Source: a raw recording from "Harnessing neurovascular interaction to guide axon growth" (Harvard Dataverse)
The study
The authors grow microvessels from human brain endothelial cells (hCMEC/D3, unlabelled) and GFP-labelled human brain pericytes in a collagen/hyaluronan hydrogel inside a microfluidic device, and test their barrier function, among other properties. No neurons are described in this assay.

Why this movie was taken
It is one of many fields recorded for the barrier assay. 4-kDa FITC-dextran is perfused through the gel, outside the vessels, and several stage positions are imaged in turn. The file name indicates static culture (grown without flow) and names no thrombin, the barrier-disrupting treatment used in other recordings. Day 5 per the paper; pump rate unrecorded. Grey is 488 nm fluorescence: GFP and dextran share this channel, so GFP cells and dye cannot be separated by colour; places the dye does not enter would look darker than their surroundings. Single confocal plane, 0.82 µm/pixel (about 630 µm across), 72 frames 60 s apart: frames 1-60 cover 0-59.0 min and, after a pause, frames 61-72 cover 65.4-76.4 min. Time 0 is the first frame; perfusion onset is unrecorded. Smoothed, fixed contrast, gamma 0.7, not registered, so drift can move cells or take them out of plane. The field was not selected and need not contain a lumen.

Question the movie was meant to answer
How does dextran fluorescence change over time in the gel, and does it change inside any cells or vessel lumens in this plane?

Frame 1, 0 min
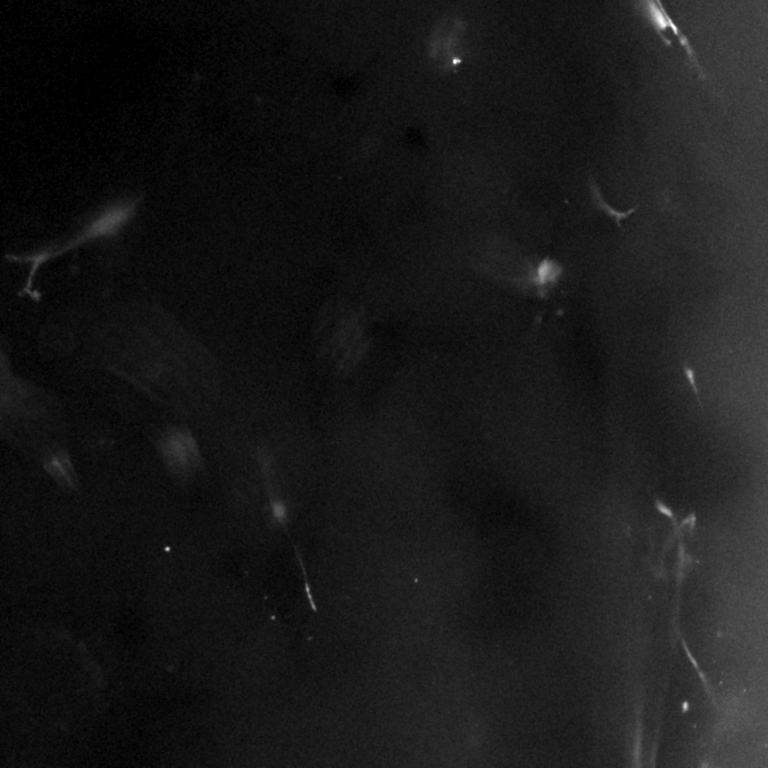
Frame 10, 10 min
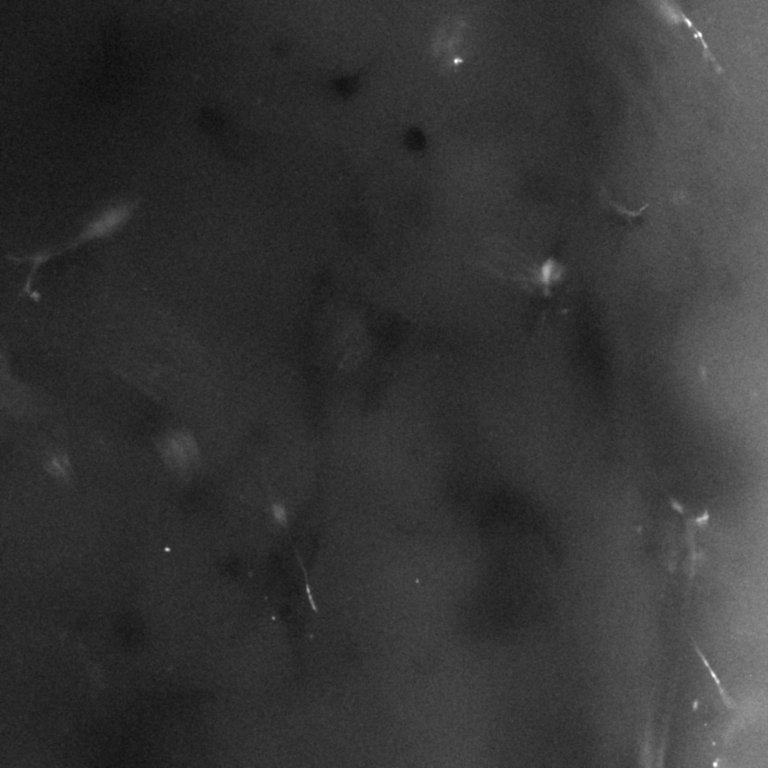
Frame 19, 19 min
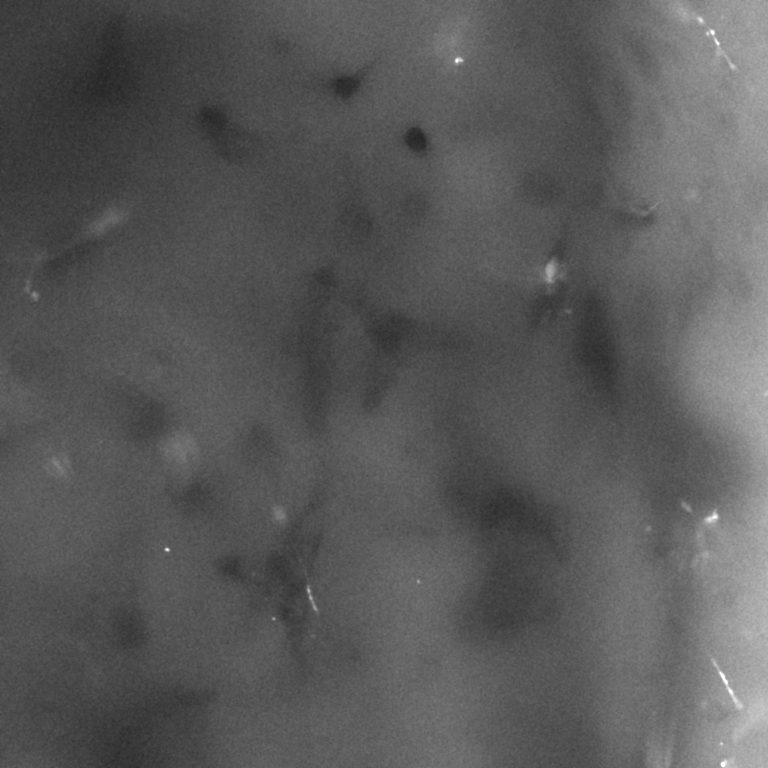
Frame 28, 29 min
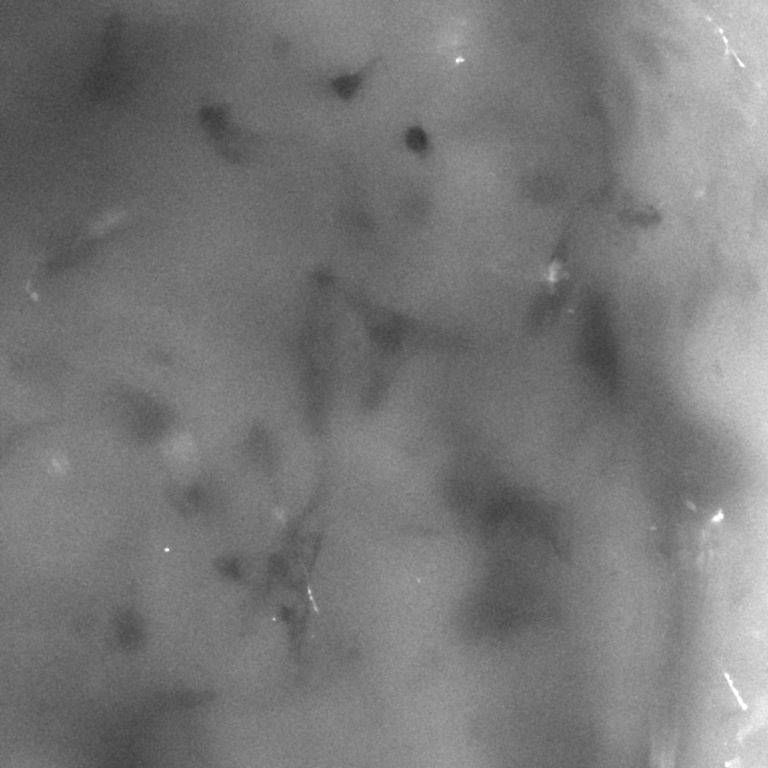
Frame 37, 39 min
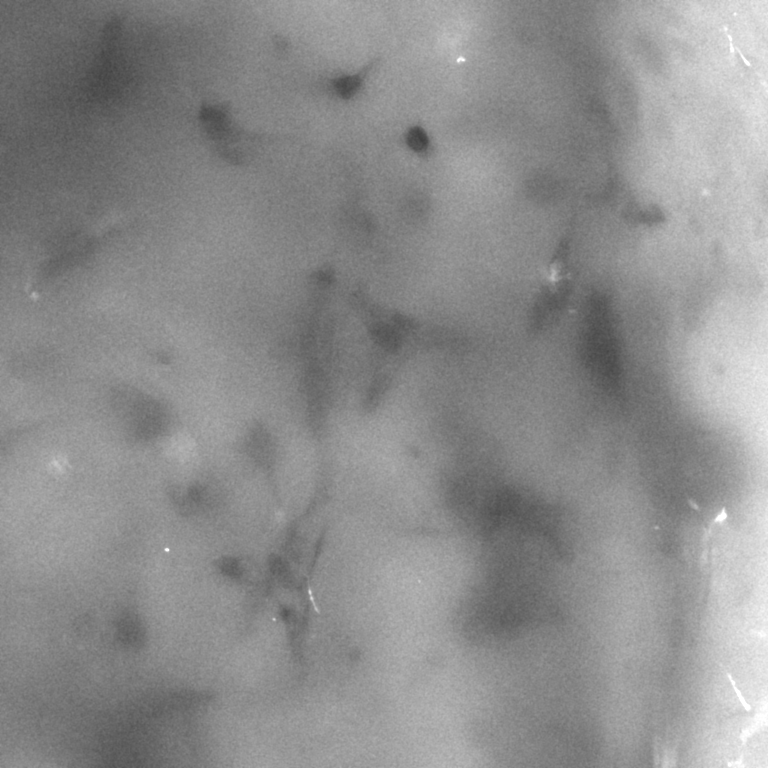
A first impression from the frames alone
Gel creeps toward the dye-entry side, with graded, decelerating displacement that parallels dye loading. Seen: flank structures move outward by about 30 µm in total, the mid-flank cell by about 12 µm and far-side cells hardly at all. Steps shrink from about 10 µm in the first 9 frames to under 2 µm late, on a similar time scale to the slowing dye rise. Known: hydrogels respond poroelastically to pressure or osmotic change. Inference: the movement is toward the presumed dye source. Pressure from that side alone should push the gel inward, so relaxation of a preloaded gel, swelling, or higher pressure on the opposite side fits better. Such strain could load cells and change matrix transport during a permeability assay.

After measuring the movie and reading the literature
Gel edge stretches toward the dye-filled side
In one of six dye-test movies, one edge of the cell-laden gel slid about 30 micrometres toward the dye-rich side while the gel's far side stayed almost still, so it was stretched, and the microscope stage did not simply drift; the other five movies do not show this and the cause is untested.

What cannot be tested here comes first: there is no pump-off, dye-free or unperfused movie and no z-stack, so the cause is open. Also, the motion did not repeat in any of the 5 other movies opened.

The motion itself is real in x. In this static-culture field, 7 of 7 markers near the right edge shifted right by 23-38 µm in an hour, three of them tracked well and four weakly; a cell further in moved about 10 µm, and 3 of 4 far-side markers moved 2 µm or less, the fourth being unreliable. A separate window search agrees: 14 of 14 accepted windows beyond 470 µm moved more than 10 µm, and 0 of 23 on the far side did. Stage drift cannot do this, because spacing between landmarks changes by 1-2% on the far side but 15-34% near the edge. The repeat was needed because my first landmark runs were placed about 21 px too low; the main result held, but a weak stretch I had reported in the neighbouring field did not.

Could the processing have made it? The movie is smoothed, shrunk, gamma-adjusted and joined across a pause. These cannot shift one side of the same frame relative to the other, and synthetic movies carrying the real brightening gave x errors of 0.3 px or less. A single plane is a real limit: GFP processes fade and dark bodies appear, so some sideways shift could come from motion through focus, and the 34% local strain may be too high.

The well-tracked edge slows with a time constant of 19-24 min, near but not equal to edge dye (28-31 min). Motion leads: half is done by 14 min, against 20 min for edge dye. Both start within the first 3-4 frames, which suggests a shared trigger such as the pump or solution arriving. That is inference, since onset was not recorded.

The right side is always brightest, and a few fleeting specks there hint at fluid beside the gel. A soft edge moving outward is the likeliest picture. Swelling, release of an earlier load, pressure from the far side and device creep all remain possible. In a high-hyaluronan device, 8 of 8 landmarks in each of two fields moved mainly away from the bright side, then largely returned in one field and partly in the other, so no rule linking direction to dye holds.

The paper's text as searched does not report gel movement. The nearest paper opened discards the first 100 µm of gel for possible interface compression. What remains new is a single measured time course of outward edge stretch, useful mainly as a warning against fixed regions of interest near a gel edge.

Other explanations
1. Stage or whole-sample drift alone: excluded for the x gradient (1-2% far-side change against 15-34% near the edge in the same frames). Under 3%.

2. Focus change sweeping tilted processes through the plane: GFP fades and dark bodies appear; peak and area measures were inconclusive (and with the misplaced centres). Seven differently shaped markers going the same way argues against it as main cause, but it may inflate the 34% strain. No z-stack exists to test it. About 20% as main contributor.

3. Cell migration or retraction: hook and cluster 252 µm apart move nearly equally, and a bright spot and dark patterns move too. About 5%.

4. Mounting, tubing or PDMS creep deforming the gel, without swelling or flow in the gel: not excluded; large reversing shifts in the high-HA device show samples do move. About 17%.

5. Tracker error from brightening: excluded for x by zero and graded controls.

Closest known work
Nearest opened: PMC7617951 (passages read), advection-diffusion in a gel chip; the authors leave out the first 100 µm of gel because of non-planar interfaces and 'possible gel compression at the interfaces'. Same: deformation near the fluid-gel interface recognised as a measurement risk. Differs: not tracked in time in the passages read, and compression is the concern. Left as new: one time course of outward edge stretch, its extent and its lead over the dye, in one field.

PMC10539030 (passages read): hydrogels in microfluidic chips are poroelastic and flow puts solid stress on cells. Same general frame; no such trace in the passages read.

PMC5714996 (listed only, not opened): fluid mobility and chemo-mechanical coupling in collagenous membranes.

PMC5577321 (listed only, not opened): hyaluronic acid swelling contributes to tissue pressure; different system.

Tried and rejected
Uniform drift (rejected by landmark-pair strain). Tracker artefact (rejected for x). The earlier apparent y bias of the tracker came mainly from my misplaced template centres: with correct centres the zero control has y error at most 0.6 px; y still errs by up to about 9 px in the graded control. Exact coupling to dye (displacement half-time leads dye by 5-10 min). A dataset rule that gels move toward the dye-rich side (0 of 5 repeats). Weak stretch in field13 (withdrawn). Overlap of field12 with field13: best patch match 0.67, candidates disagree. A dense displacement map: 42 of 576 windows passed on a coarse grid and 47 on a finer one, so the map is sparse. Peak and area as a focus measure: inconclusive.

